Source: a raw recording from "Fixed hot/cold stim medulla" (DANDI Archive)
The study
Live larval zebrafish are imaged while the water flowing past them is warmed and cooled, to ask how medulla neurons represent hot and cold.

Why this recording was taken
It is one of many optical planes recorded one after another, each during its own run of a similar temperature sequence; it was not chosen for what it shows. Fish 71, 6 days post fertilisation, nac -/-, Elavl3-H2B:GCaMP6s; plane index 15, aimed at the medulla, though neighbouring regions may be included. The indicator is in neuronal nuclei: each small spot is a nucleus, brighter when its neuron is active. One grey panel, 171 frames, each a 6.3 s average, 0-1068 s; 0.893 µm per pixel. Approximate water temperature: 24.6 °C until 41 s; 21.0 by 91 s; 23.6 by 117 s; 27.4 by 175 s; 30.8 by 231 s; near 30.4 until 322 s; 21.1 by 437 s; 19.7 by 510 s; 23.6 by 558 s; near 24.2 until 635 s; 29.0 by 669 s; about 30 until 765 s; 26.0 by 825 s; 24.5 by 885 s; 19.6 by 980 s; 25.9 by 1025 s, then about 25.5. Smoothed, fixed contrast, no motion or bleaching correction; focal drift is possible, orientation uncertain, and brief events are averaged out.

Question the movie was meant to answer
Does the brightness of any nuclei change with water temperature, and if so where and when?

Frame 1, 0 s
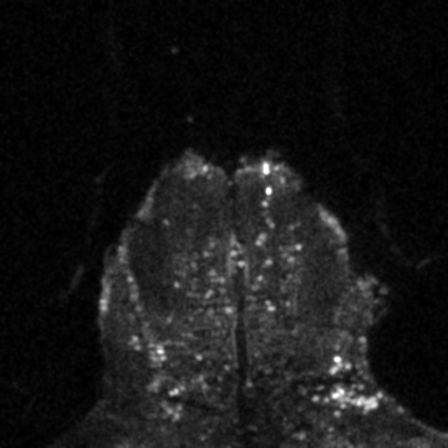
Larval zebrafish sense water temperature partly through trigeminal and other sensory endings in the skin, whose axons enter the hindbrain. In earlier larval work, medulla neurons transformed this input into signals tied to heating or cooling, some following temperature itself and some its rate of change, which can then guide swimming. This experiment drives that pathway with repeated warming and cooling. Elavl3 places H2B:GCaMP6s in neuronal nuclei, where calcium arriving after spiking makes the indicator brighter; its slow decay and the 6.3 s averaging will show sustained activity better than single bursts.

The water is at its baseline of about 24.6 °C, before the first cooling. The two halves of the hindbrain flank a dark midline gap, probably ventricle or a cell-poor seam, with scattered nuclei on both sides. Their tapered, lobed end is probably caudal, because in other planes of this fish the same taper narrows into the spinal cord; the wide end is then rostral. Dim lateral zones with few nuclei are probably neuropil or fibre tracts. The brightest nuclei form clusters far from the midline, denser on one side, and a few lie at the caudal tip of that half. That asymmetry may mean ongoing activity, uneven expression or a tilted plane; one frame cannot separate these. Nor can I assign these clusters to named nuclei. Temperature tuning will require brightness that follows the water repeatedly in the same cells.

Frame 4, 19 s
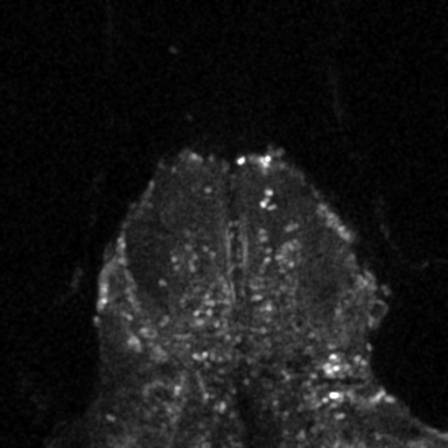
The water is still near 24.6 °C, so temperature has given these neurons nothing new to encode, and most of the change is probably the optical plane moving to another depth. Anatomy and nuclei change together: the dark midline gap closes along its rostral end, paired thin walls lengthen caudally, and new groups of nuclei come into view beside the midline. Calcium could brighten nuclei within seconds, but it could not redraw these borders. The shift is largest in the first 6 s and smaller by 13 to 19 s, as if the preparation or focus were settling. Another plane of this fish drifts in the same way at the start of its run, which favours the preparation over a chance movement.

The midline gap therefore has depth-dependent walls, which fits a ventricle better than a simple cell-poor seam. The bright lateral cluster on the denser side persists, though rearranged, while its counterpart largely fades, so tilt may contribute to the asymmetry. Nuclei seen at 0 s cannot safely serve as the baseline for later ones; 19 s is a better reference if the plane now holds.

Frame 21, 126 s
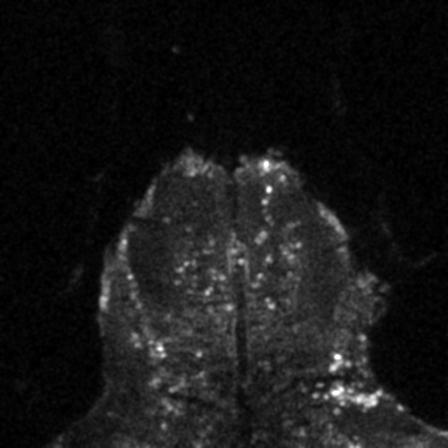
Before or just as cooling starts, neurons on both sides of the midline brighten together: at 38 s a paramedian group, stronger on one side, and a transverse row crossing the midline light up while the surrounding anatomy holds still. They dim by 57 s, brighten more weakly at 63 to 75 s, and flash as strongly again at 101 s, near the coldest water. With approximate timing and 6.3 s averages the first bout may overlap the onset of cooling, but recurrence at different temperatures suggests shared bouts, spontaneous or linked to swimming, though no behaviour is shown here.

Other neurons follow the cold. Cells along the lateral rims of both halves grow brighter as the water cools, about 35% above their 19 to 31 s level by 94 to 101 s in closely matching anatomy, while the neuropil between them changes by only about 3%. Two nuclei on the denser side join them. One beside the midline is bright by 75 s, the other, at the edge of an oval cluster, by 88 s, and both stay bright at 107 s. One cooling cannot establish tuning.

On rewarming, pairs of nuclei flanking the gap light up at about 119 s. By 126 s the midline gap has reopened rostrally and the nuclei are rearranged, so the plane has shifted. The 19 s reference holds only through about 107 s, and later dimming cannot be read as rewarming.

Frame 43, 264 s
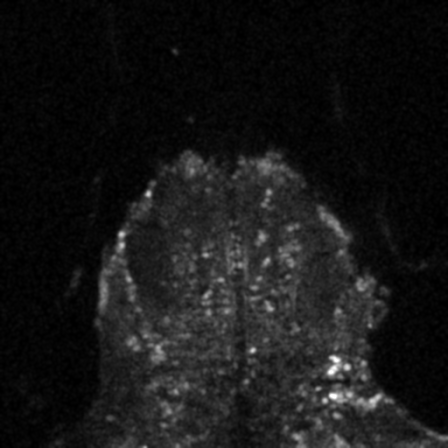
As the water warms from about 24 to 31 °C, this plane shows no broad heat response: at closely matching anatomy, 126 to 132 s against 220 to 239 s, most nuclei keep their brightness or dim slightly. The bright lateral clusters on the denser side were already bright in cooler water and may reflect steady activity or high indicator levels.

The tissue keeps changing depth. The midline gap narrows at about 138 to 151 s, is open again by 157 s, partly closes at 201 to 214 s, reopens by 220 s and narrows once more from 258 s. Each opening accompanies a warming ramp and each closing a plateau, so thermal movement of the preparation is a likely cause. Warming is best read within two separate windows, about 157 to 195 s and 220 to 245 s.

In the first, the most caudal nucleus on the rim opposite the denser side is dim at 163 s (about 26 °C) and bright by 188 s (27.5 °C). It stays bright through 214 s although the plane moves, looks weaker at 239 s and is visible again at 251 s. It is a candidate for activation by warm water. A nucleus on the denser side's rim flashes alone at 251 s, without any temperature change, and is probably a spontaneous or movement-linked event.

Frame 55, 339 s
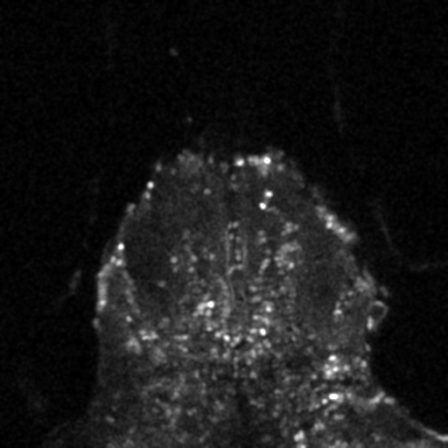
Neurons in several regions brighten together as the water leaves its hot plateau. The increase is faint by 327 s and strong by 339 s, when the water is near 29 °C. It includes groups on both sides of the midline, a transverse row crossing it rostrally, and nuclei at and just rostral to the caudal tip of the denser side. Borders shift only slightly from 327 to 339 s and the bright lateral clusters barely change, so calcium activity explains this better than depth, although small drift may contribute. A response to falling temperature is plausible while the water is still hot. The pattern resembles the 38 s episode, so shared arousal or swim-related activity remains possible.

A few neurons do the opposite. The plane shifts by 270 s, then holds fairly well through the plateau near 30 °C. A nucleus beside the midline on the denser side, with a close neighbour, is bright from 270 to 320 s, loses about half of that brightness by 339 s as cooling begins, and was dim at 19 to 31 s in similar anatomy. This is a good candidate for a heat-activated neuron. The most caudal rim nucleus on the other side is also bright through the plateau, but it has not dimmed by 339 s.

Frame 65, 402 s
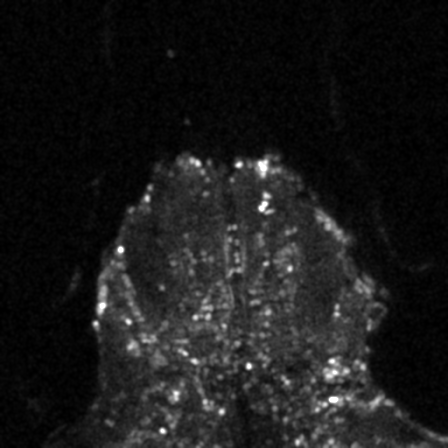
The neurons that brightened at the start of cooling remain active in uneven bouts as the water keeps cooling. The paramedian group on the less dense side and the row crossing the midline are strongest at 358 to 371 s (about 27 °C), drop within one average at 377 s, brighten again at 390 to 396 s and are dimmer at 402 s (near 24 °C). They therefore do not follow cold itself. Recurrent bouts linked to arousal or swimming fit better than a single adapting response to cooling, and nuclear calcium would smooth each one.

Neurons of the lateral rims behave more steadily. They were low in hot water and rise throughout the cooling, to about 1.3 times their early baseline by 396 to 402 s, a graded change that could report temperature. The heat candidate beside the midline has faded by 364 s, as withdrawal of heat would produce. A small group just rostral to the caudal tip of the denser side goes on rising to about 396 s.

A single nucleus just rostral to the row emerges by 371 s and is bright from 383 through 402 s, another possible cold-activated neuron. The plane also drifts during this cooling: by 383 to 402 s an oblique line of nuclei appears rostrally and the caudal tips change, so part of the late row fading and the new nuclei may reflect depth.

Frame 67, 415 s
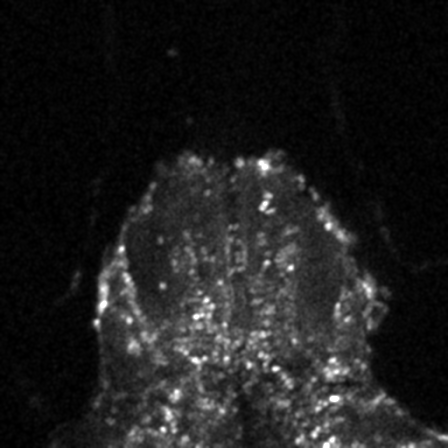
Neurons in the transverse row crossing the midline brighten again within one 6.3 s average, while the water continues to cool at about 23 to 24 °C. At 408 s several nuclei in the row and a few in the less dense side's paramedian group stand out, while the nearby midline walls hold almost still, so calcium activity probably contributes. If these are the cells active at 352 s, a response limited to warm water or a single adapting response to cooling fits less well, and recurrent bouts linked to arousal or swimming fit better.

By 415 s the tissue has changed depth: the walled midline compartment changes form, the lateral rims redraw, and nuclei fill in around the row. The extra nuclei there cannot be counted as newly active. A swim attempt could link the activity to the shift, but no behaviour is shown. The possible cold-activated nucleus is still bright at 408 s, then much dimmer at 415 s, probably because it left the plane; its tuning stays unresolved.

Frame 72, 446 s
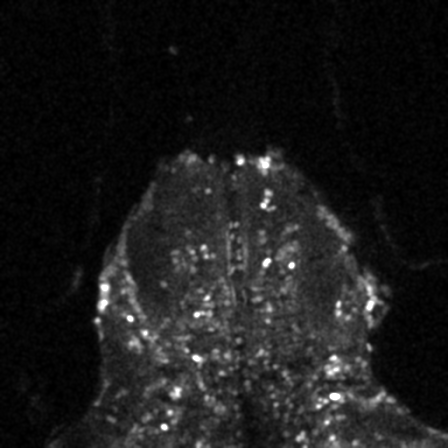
Many neurons become or stay active as the water cools from about 22.5 to 21 °C, and the strongest do so in a sustained way. On the denser side, a nucleus beside the walled midline compartment is faint at 415 s, clear by 421 to 427 s and stronger from 433 to 446 s. A second, at the edge of the more lateral oval cluster, stays bright throughout. They match the pair that brightened in the first cooling at similar temperatures, and anatomy here closely resembles 88 s, so they are probably the same cells repeating a sustained cold response.

They are not alone. Neurons along the lateral rims of both halves are now about 1.6 to 1.8 times as bright as at 19 to 31 s, and nuclei in the rostral tissue are also raised, while the neuropil and the bright lateral clusters differ by only about 3%. A general brightening of the indicator in cold would affect all of these alike, so cell-specific activity is likelier. The transverse row, in contrast, falls quiet by 427 s.

The compartment walls sharpen and the crowded rostral nuclei thin out by 427 s, so the plane was still settling and the earliest brightening is ambiguous. The further rise after 427 s, with those walls nearly still, is better evidence for calcium. Rewarming will test whether it reverses.

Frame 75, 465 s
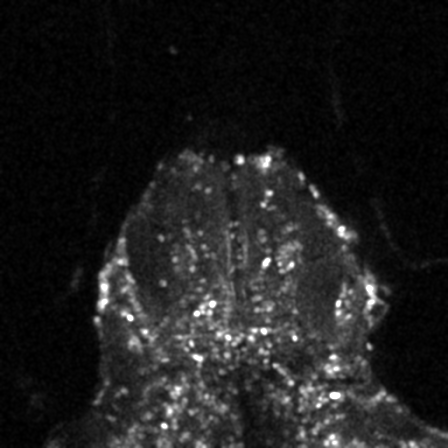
The candidate cold-activated neuron beside the midline compartment stays bright as the water creeps down to about 20.6 °C, extending its sustained activity in the cold. The lateral rim neurons on both sides also stay raised, so this is a shared cold-associated state rather than one unusual cell. The candidate's partner at the edge of the oval cluster dims from 452 s while neighbouring nuclei in that cluster become clearer, so it is probably slipping partly out of the plane rather than falling silent.

The transverse row, nearly quiet at 446 s, brightens at 452 s and is more than twice as bright by 465 s, along with the less dense side's paramedian group. A string of nuclei on the denser side's caudal rim lights up with them. The plane drifts a little as well: by 465 s the oblique line of rostral nuclei seen at 383 to 402 s has returned, so depth may add to the change near the row. But anatomy changes very little from one average to the next here, and the row rises quickly, so a new bout of activity is the likelier main cause.

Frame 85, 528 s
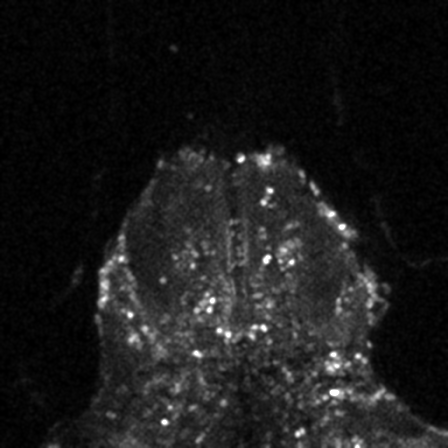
The neurons of the transverse row and the less dense side's paramedian group fire in recurring bouts while the water sits near its coldest, about 20 °C. Both are bright at 477 s, a little weaker by 484 s, strong at 496 s, weaker at 509 s and strong again at 515 s. From 509 to 515 s the midline walls, lateral rim and oval cluster's outline hold still, so this last rise is probably calcium. Such recurrence at nearly steady temperature argues against simple cooling or warm-water tuning; spontaneous or swim-related bouts fit better. The 515 s rise falls near the turn to warming, but the 496 s rise precedes it.

Beneath these bouts runs a sustained response. The lateral rim neurons on both sides stay about 1.6 to 1.8 times their early baseline through 484 to 509 s, against a 7% change in the neuropil, and an isolated nucleus in the less dense side's neuropil brightens strongly by 490 to 500 s. The cold candidate beside the midline compartment stays bright through 528 s. The water is still only about 21 °C, so its reversal remains untested. By 528 s one end of the compartment looks closed and rostral nuclei thin out, so a depth shift probably contributes to the final dimming.

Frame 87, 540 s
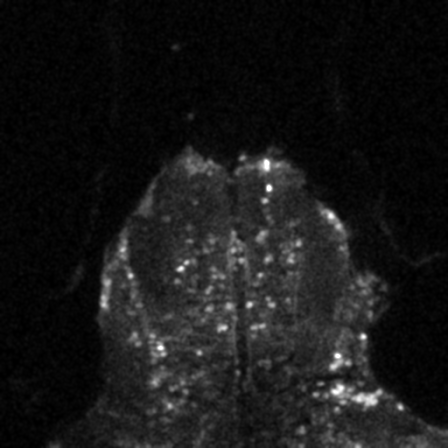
The hindbrain moves through the optical plane as the water rewarms from about 21 to 22 °C, so this interval says little about which neurons stop firing. The walled midline compartment blurs at 534 s, and by 540 s the midline gap runs open between paired walls through the level where the transverse row crossed. The oval cluster breaks into different nuclei and the lateral rims redraw, which calcium could not do. Because the row gives way to an open gap, its midline cells probably lie just above or below a ventricular space.

The cold candidate stays bright at 534 s and is replaced by a dimmer nucleus at nearly the same place at 540 s. The lateral rims dim as well. Reversal on warming would look like this, but so would loss from the plane, so the test is spoiled here.

Pairs of nuclei flanking the gap remain bright at 540 s. They lie where pairs lit up at 119 s, also early in a rewarming. The gap has now opened in every warming ramp so far, from 91, 149, 208 and 510 s, and another plane of this fish shifts in the same way. Thermal movement of the preparation is therefore likelier than chance movement or swimming, and depth will tend to confuse any response to heating rate.

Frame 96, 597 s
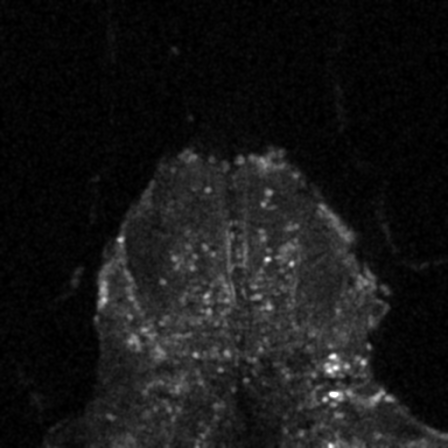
Until 559 s the hindbrain holds fairly still, and nuclei flanking the open midline gap dim as the water reaches 23.6 °C. The clearest pairs are bright at 540 to 547 s, weaker at 553 s and nearly gone by 559 s, while the gap walls barely change. Falling calcium probably explains this, either because a bout ended or because cold drive was withdrawn; one decline cannot separate these.

At 565 s nuclei blur, as if the brain moved during that average, and at 572 s sharp groups of neurons flash together: a column in the caudal part of the less dense side, a broken row on both sides of the gap and a nucleus on the denser side's rim. They fade by 578 to 584 s. A swim or struggle bout would explain both the blur and the flash, although no behaviour is shown.

The walled compartment returns by 578 s and sharpens by 597 s, allowing a better test of rewarming. The lateral rims, about 1.6 to 1.8 times baseline in the cold, are back to about 0.9 to 1.0. The nucleus placed like the cold candidate is still moderately bright at 578 s but keeps fading and by 597 s has about 40% of its brightness in the cold. These neurons therefore lose their signal on rewarming, as cold-driven cells should, though the candidate does so slowly and the match in depth is only fair.

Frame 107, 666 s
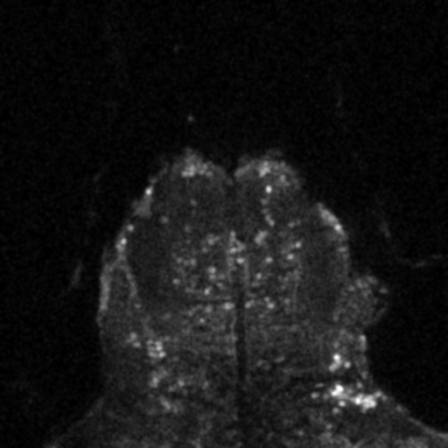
With the water nearly constant at about 24 °C, most neurons that were active in the cold stay dim. In fair to good anatomical match, nearly half of the nuclei were over 40% brighter at 484 to 509 s (20 °C) than they are at 597 to 635 s, and about 1% were that much dimmer. Depth mismatch should replace cells in both directions, so this one-sided difference points to widespread cold-associated activity. The present level also resembles that at 19 to 31 s, when the water was equally warm.

Some activity is independent of temperature. A nucleus on the less dense side's lateral rim brightens from 609 s, peaks around 622 to 628 s and is weaker by 641 s, before appreciable heating and with nearby borders almost still. It is probably spontaneous or movement-linked. The cold candidate beside the compartment keeps fading to its early baseline by 622 to 635 s. Its partner at the oval cluster's edge is near baseline too, though slight depth drift makes it come and go.

Between 641 and 653 s, as heating begins, the hindbrain shifts depth: the midline gap opens rostrally and the caudal tips become rounded. This new plane largely holds to 666 s, near 29 °C, without a broad heat response. The gap has now opened in five warming ramps, so newly visible nuclei are not evidence of heat activation.

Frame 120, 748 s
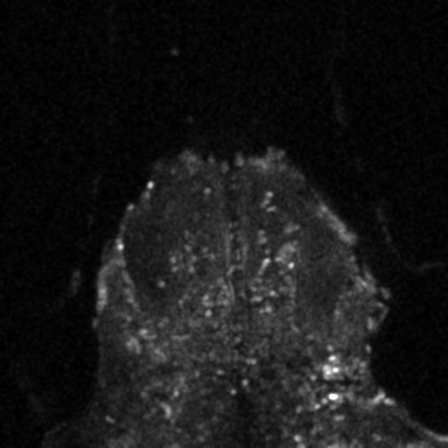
Most neurons in this plane keep nearly the same activity while the water stays near 29 to 30 °C, so sustained heat does not drive a broad response here. The open gap and lateral clusters change only gradually from 666 to 735 s. The plane is nevertheless drifting: anatomy at 716 to 735 s differs clearly from that at 666 s, so slow changes in single nuclei are not safe evidence. Because this plane came into view only as heating began, it cannot show whether these cells had already risen with warming.

The most caudal rim nucleus on the less dense side is an exception worth noting. It is bright at 666 s, brighter by 723 s, and was bright above about 27 °C in the first heating but dim at 547 s in cool water at similar depth. It remains a candidate for activation by warm water. A nucleus on the denser side's rim flashes at 729 s at constant temperature, probably spontaneously or with movement.

Between 735 and 748 s the tissue changes depth: the walled compartment returns and the caudal tips flatten together. It also returned on earlier plateaus once a warming ramp had ended, so relaxation of the preparation after heating is likelier than a sudden fish movement. In this plane the nucleus beside the midline that was bright on the first hot plateau is visible again.

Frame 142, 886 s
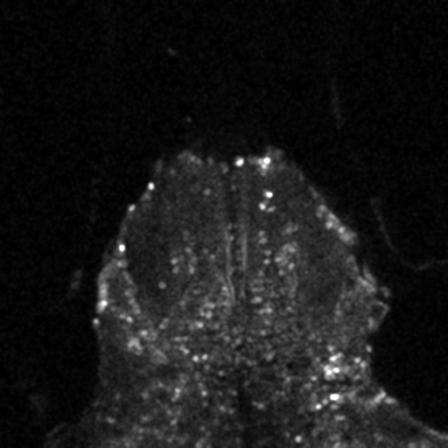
Two sets of neurons change in opposite directions as the water leaves its second hot plateau. The heat candidate beside the midline on the denser side is bright at 754 to 767 s, near 30 °C, begins to fade as cooling starts and is close to its dim level by about 835 s. It repeats the first plateau, when a nucleus at the same place in closely matching anatomy was bright and faded at the same turn, so it is now a good candidate for a heat-activated neuron. The caudal rim nucleus on the other side is also bright until about 811 s, but it brightens again at 886 s in 24.5 °C water, so heat is not its only drive.

Neurons at and just rostral to the caudal tip of the denser side do the reverse. They begin to brighten by 773 s, are strong by 811 to 817 s (about 26 to 27 °C) and stay fairly bright through 886 s. Similarly placed nuclei rose at 339 s, so a response to cooling or release from heat is plausible. Depth drifts during this cooling, which weakens the case.

The row and paramedian group add only a brief bout at 798 to 811 s. The cold candidate was modestly brighter in hot water at 748 s, about half its level in the cold, and is back at baseline by 842 to 886 s. Mild activity in heat therefore complicates its cold tuning.

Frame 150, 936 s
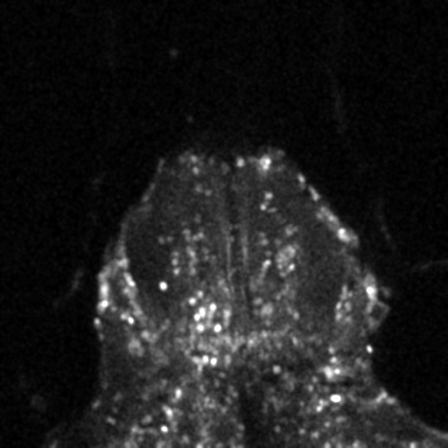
The candidate cold-activated pair on the denser side lights up again as the water cools from 24.5 to about 22 °C. The nucleus beside the midline compartment and the one at the oval cluster's edge are dim at 886 to 892 s and clear from 911 to 917 s through 936 s. Anatomy at 917 s resembles 886 s and matches 88 s, in the first cooling, still better, so calcium is the likelier cause. The lateral rim neurons rise with them, more clearly on the less dense side. This third rise near 23 °C strengthens the case for cold tuning, although the first nucleus's milder brightness in hot water remains unexplained.

On the less dense side, an isolated nucleus in the probable neuropil and the paramedian group also brighten, with part of the rise between 917 and 930 s while nearby walls hold. The same neuropil nucleus was bright in both earlier cold periods. The transverse row flashes at 898 to 905 s, is fading at 911 s and is gone by 917 s; rim nuclei flash with it, suggesting a shared, perhaps movement-linked, bout. Blur at 936 s makes the group's final surge uncertain.

Caudal-tip nuclei do not rise further and several weaken by 936 s, although cooling has sped up again. Release from heat therefore fits them better than cooling rate.

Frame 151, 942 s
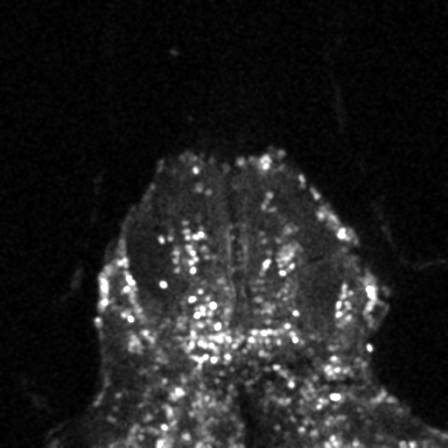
Neurons on both sides of the hindbrain become active together as the water cools through about 21.6 °C. Between 936 and 942 s the transverse row changes from a diffuse band to many bright nuclei. A column farther caudal on the less dense side, an inner lateral cluster on the denser side and two nuclei just rostral to the row also brighten, and the lateral rims rise too, by about a fifth on the less dense side and two fifths on the other. The tissue sharpens and the midline compartment partly re-forms, so recovery from movement or a depth shift adds to the change. However, the isolated neuropil nucleus and the bright lateral clusters change much less, so widespread calcium activity is likely too.

The previous average looked motion-smeared, so a swim or struggle bout may have driven this recruitment, with nuclear calcium lagging behind; no behaviour is shown. The blur followed by a flash of the row and caudal column repeats what happened at 565 to 572 s, when the water was warmer, near 24 °C. Cold may have made this bout larger, but it is not required for one.

The paramedian nuclei remain bright in the sharper tissue, making their surge at 936 s more credible. The cold-candidate pair also brightens, but amid such broad activity this adds little evidence for cold tuning.

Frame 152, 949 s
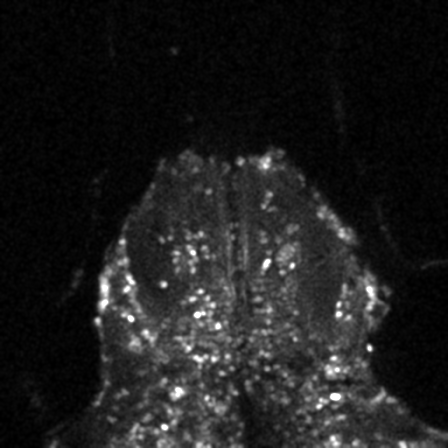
The widespread activity subsides within one average while the water keeps cooling to about 21.2 °C, so cold alone is not sustaining it. The caudal column on the less dense side keeps nearly the same arrangement but dims, as falling nuclear calcium after a brief bout would look. The transverse row loses most of its added brightness, and the two nuclei just rostral to it disappear.

The row has dropped about this fast before, at 371 to 377 s and 396 to 402 s, so the speed does not by itself require a change of depth. Depth probably contributes at the edges: the midline compartment changes form, rostral nuclei rearrange, and caudal rim nuclei on the denser side fade. Similarity between the two averages is nonetheless high, and calcium explains most of the fall.

The candidate cold-activated neuron beside the compartment stays bright, as does one nucleus at the oval cluster's edge, although its neighbour there dims. The less dense side's lateral rim also keeps most of its signal. Outlasting the shared bout makes a separate, sustained cold drive more plausible, though persistent activity unrelated to temperature remains possible.

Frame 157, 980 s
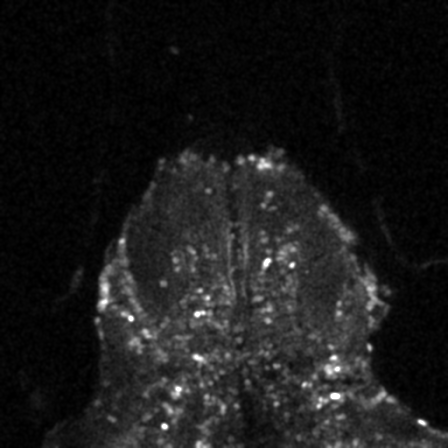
Most neurons recruited in the shared bout fall back toward quiet while the water reaches its coldest, about 19.6 °C, so their activity does not track cold itself. The caudal column on the less dense side dims progressively from 949 to 980 s in nearly the same arrangement, as nuclear calcium clearing after a bout would look. The isolated neuropil nucleus loses most of its brightness by 955 to 961 s, and the paramedian group shrinks to a few bright cells. Nuclei around the row and rostral to it also rearrange, especially by 955 s, so depth drift probably adds to the losses there.

The cold-candidate pair does the opposite: the nucleus beside the midline compartment and the one at the oval cluster's edge stay bright throughout, at about three and two times their early baseline, while the walls beside them barely move. Anatomy closely matches 446 s, in the second cold period, when both were equally placed and bright. The lateral rims lose the bout's peak but remain about 1.4 to 1.5 times baseline, with the neuropil only 3% higher. This separation of steady cells from fading neighbours is strong evidence for sustained cold drive, although steady activity unrelated to temperature would look the same until rewarming tests it.

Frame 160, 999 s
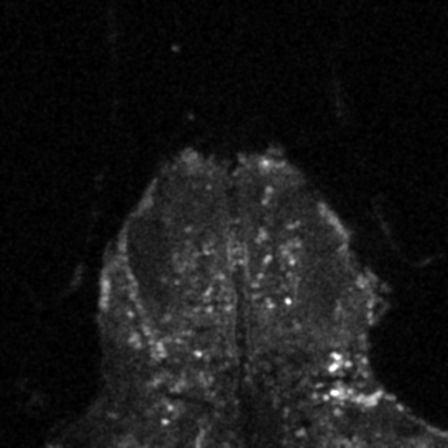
The hindbrain moves to another depth early in the rewarming, so the test of the cold candidates is again only partly readable. Up to 993 s the water has barely left its coldest (about 20 to 21 °C during that average) and the compartment walls largely hold. The nucleus beside them softens but is still more than twice its early baseline, and its partner at the oval cluster's edge stays bright. The less dense side's paramedian group and the lateral rims dim over the same period, probably as calcium from the earlier bout continues to clear, with some help from depth.

By 999 s, near 22 °C, the gap runs open rostrally between paired walls, crowded nuclei there thin out and the caudal tips blur. Both candidates are dimmer, as withdrawal of cold drive would produce, but loss of focus explains it equally well. A bright nucleus appears rostral to the oval cluster. The same place was dim at similar depth in the earlier rewarmings at 126 and 540 s, so it is probably active now rather than merely revealed, but it is not a repeatable response to warming.

This is the sixth warming ramp in which the gap has opened. Such regularity favours thermal movement of the preparation over swimming as the cause.

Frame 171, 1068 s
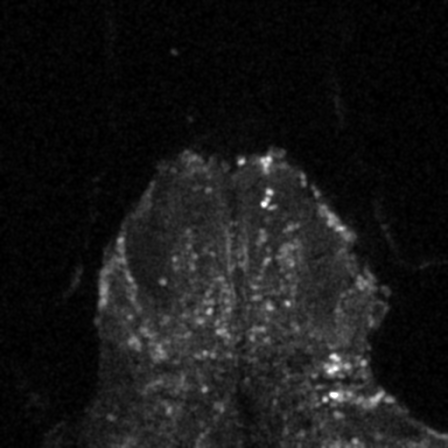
Neurons just rostral to the caudal tip of the denser side become more active as the water rewarms to about 26 °C and settles. Between 1005 and 1043 s this short column brightens by about a third while the gap walls and rims move little, so calcium is the likely cause. Because this rise comes with warming from cold, release from heat alone does not explain these cells, if they are the earlier ones; a preference for intermediate temperature or recurrent spontaneous activity fits better.

At 1043 s small pairs on both sides of the gap light up together at steady temperature, with nuclei on the denser side's rim. They lie where pairs were bright at 119 and 540 s and were dim at 1012 and 1037 s, so they are probably the same cells in another shared bout. The bright nucleus rostral to the oval cluster stays steady through 1043 s.

By 1055 s the tissue changes depth and the walled compartment returns, in anatomy that closely matches 19 to 31 s. There the cold candidate and its partner are back near their early baseline, about 1.1 and 1.0 times, and the lateral rims are at about 0.9. Cold-raised cells have thus returned to baseline in every later warm period that could be compared. Reversal is now well supported, especially for the rims, though cell identity across depth shifts is not proven.

